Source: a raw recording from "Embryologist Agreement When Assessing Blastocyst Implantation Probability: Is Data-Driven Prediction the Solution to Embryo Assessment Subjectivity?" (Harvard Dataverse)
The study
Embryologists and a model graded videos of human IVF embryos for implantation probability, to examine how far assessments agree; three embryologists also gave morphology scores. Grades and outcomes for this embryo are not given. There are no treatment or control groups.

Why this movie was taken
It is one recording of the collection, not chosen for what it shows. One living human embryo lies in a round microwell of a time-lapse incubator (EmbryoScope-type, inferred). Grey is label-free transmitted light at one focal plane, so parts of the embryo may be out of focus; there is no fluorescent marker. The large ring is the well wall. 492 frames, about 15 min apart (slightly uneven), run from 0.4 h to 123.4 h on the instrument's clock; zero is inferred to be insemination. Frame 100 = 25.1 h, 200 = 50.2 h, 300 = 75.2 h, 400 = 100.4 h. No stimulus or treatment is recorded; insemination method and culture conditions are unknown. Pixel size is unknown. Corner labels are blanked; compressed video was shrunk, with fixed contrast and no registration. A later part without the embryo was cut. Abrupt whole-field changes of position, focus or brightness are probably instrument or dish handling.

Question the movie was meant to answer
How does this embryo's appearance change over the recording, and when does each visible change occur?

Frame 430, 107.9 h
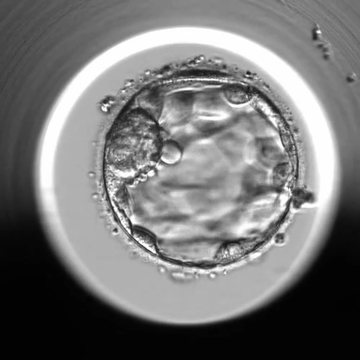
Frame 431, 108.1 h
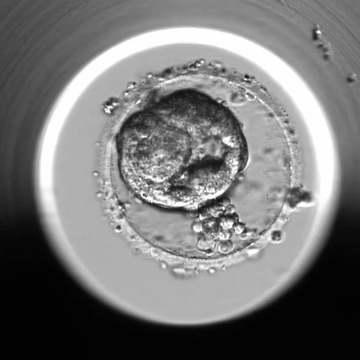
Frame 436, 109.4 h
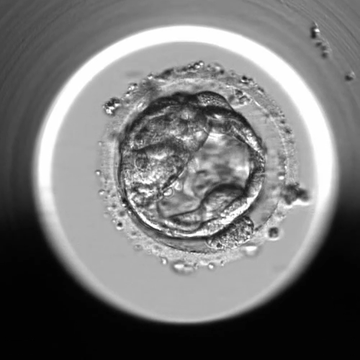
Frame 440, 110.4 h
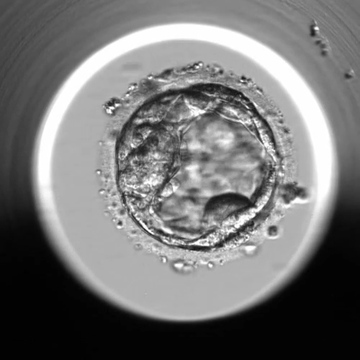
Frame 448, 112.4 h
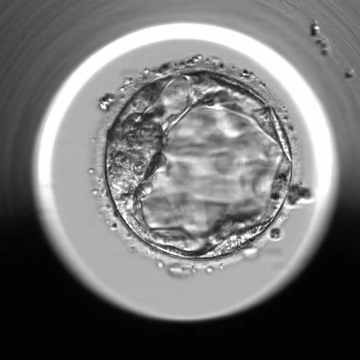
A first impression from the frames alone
One wall site hosts strip retraction, an exposed external body, a persistent dome and then inward loss of a cell. Seen: a granular strip draws into a rounded body in the lower wall by 107.9 h. At 108.1 h the collapse exposes a vesicle-covered body nearby. From about 109 h a wall cell domes into the cavity close to that body; it crumples at 112.4 h, rounds up by 112.6-113.6 h and detaches at 115.4-115.6 h. Inference: this may be one story, with a local junction failure followed by sealing and elimination of the damaged cell toward the fluid. In other epithelia, neighbours can expel injured cells without opening the barrier. The extruding cell would then mark the leak site. The notes treat collapse and extrusion mostly as separate events.

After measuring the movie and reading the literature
One wall site loses two cells, opposite ways
In one human IVF embryo, a very flat stretch of outer wall balled up within 15 minutes just before the fluid-filled cavity collapsed, a cell-sized blebbing body then lay outside the wall at that spot, and about four hours later a separate wall cell at about the same spot rounded up and was shed into the cavity.

The tests that would prove the idea cannot be run: there is no fluid tracer, junction label, second focal plane or faster sampling. The full sequence was seen in 1 embryo and in 0 of 3 other movies, only one of which was a fair test. What follows is a case description.

An expanded human blastocyst is a bag of fluid with a wall one cell thick. Up to 107.6 h the lower right wall in focus is an unusually long, thin layer spanning about 90 degrees. In the next frame it is gone from most of that span and a granular dome stands there, just as the growing wall first shrinks. The image change is concentrated at 0-90 degrees while zona sharpness hardly alters, so focus is not the reason. Fifteen minutes later the embryo has collapsed. A cluster of blebs lies outside the wall at the dome's angle; within about an hour it is a smooth body the size of a cell.

The inward loss is also real. A wall cell domes into the cavity, crumples at 112.6 h, rounds, stands on a narrow foot and floats free at 115.6 h. The angles overlap: retracted body about 48-82 degrees, outside body about 45-84, dome about 35-85, rounding cell about 50-90. Well drift is at most 0.3 pixel and in-plane rotation about 10-15 degrees. But the dome is already there at 108.1 h beside the outside body. They are different objects, so the idea that the leaking cell was pushed into the fluid needs changing: apparently two cells left one site in opposite directions.

Several results weigh against a simple story. A neighbouring cell at 0-22 degrees changed in the same interval, and a bleb near the inner cell mass appeared one frame earlier. Few wall cells lie in focus, so matching angles are not rare. In KWGY_765, rounded wall cells are seen at or before two contractions, but neither left a cell outside or shed one inward. The leak, the cell's identity across the collapse, and cause remain inferred.

The record does not mention this and the source paper could not be found. Collapse with suspected junction failure is known, as are cells outside blastocysts and, rarely, trophectoderm cells moving inward. I found no paper following one wall site through all these steps. A bolder reading, that the expelled cell re-entered the wall, is not excluded but optics may explain it. A membrane label with a fluid tracer would decide.

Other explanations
1. Mitotic rounding of the flat cell began the leak (about 30%; compatible with the best explanation). For: flat-to-round within 15 min; published mural mitosis about 51 min; rounded wall cells at or before 2 of 2 contractions in KWGY_765. Against: no clear division of the external body at 431-436.
2. The external body was an older excluded cell squeezed under the zona and exposed by collapse (about 25%). For: it could have been part of the granular strip. Against: at 400-429 the strip looks like one smooth layer tapering at both ends, and it balled up before full collapse.
3. Coincidence of the later inward loss (about 40%). For: few wall cells lie in the focal plane (about ten or fewer by eye), so a match within 15 deg is not rare; depth unknown. Against: overlap survives registration.
4. Leak elsewhere, the strip retracting as its first consequence (about 35%). For: the 0-22 deg cell changes at the same time and an inner-cell-mass bleb appears at 429. Against: at 430 radius had fallen only 1.5 px and most of the wall was little changed.
5. Artefact of drift, focus or splicing (under 3%): checks.
These overlap and do not sum to 100%.

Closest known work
Nearest opened: PMC7813684, bovine; over 42% of expanded blastocysts have cells or fragments outside, about 37% of extruded cells TUNEL-negative. Same: cells outside an expanded wall. Differs: fixed material, no live event.
PMC10546075 (opened): meta-analysis of human spontaneous collapse; mechanism unclear, cites compromised trophectoderm cells or junctions. Same: collapse. Differs: no cell followed in passages read.
PMC6993169 (opened): collapse in EmbryoScope movies; suggests gap-junction failure. Differs: no leak site or cell loss in passages read.
PMC10310642 (opened): cells or debris left in the human zona, mostly chromosomally abnormal. Differs: collected at hatching, origin not watched.
PMC7618924 (opened): live human blastocysts; growth-collapse cycles, mitotic timing, rare trophectoderm cells moving inward. Differs: no link between collapse site and lost cell in passages read.
PMC13059644 (opened): collapse correlates with fragmentation per embryo. Differs: no position within an embryo.
PMC10482390 (not opened; abstract opening only): two-way cell extrusion in Xenopus skin.
Mouse work tying trophectoderm mitosis to cavity leakage is recalled from memory and was not found; a lead only.
Left as new: one live human case in which strip loss, collapse, an outside cell and a later inward loss share one wall site.

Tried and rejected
Registration on well debris: drift negligible. Local control by sector: change at 429-430 concentrated at 0-90 deg, but includes a second cell. Radial kymographs at five angles: wall edge reaches the zona near frame 444; cell layers not separable afterwards. Texture-mask area for collapse size: failed on expanded frames, not used. Frame-difference peaks: flagged 431 in the main movie and 534 and 547 in KWGY_765, all visible contractions; no expanded-blastocyst collapse found in the other two in the frames viewed. The reading that dome and external body are one was rejected because both are visible at 431-440. Not runnable: leak position, junctions, cell identity across 430-431, depth, out-of-plane rotation, and clustering across the 143 movies.

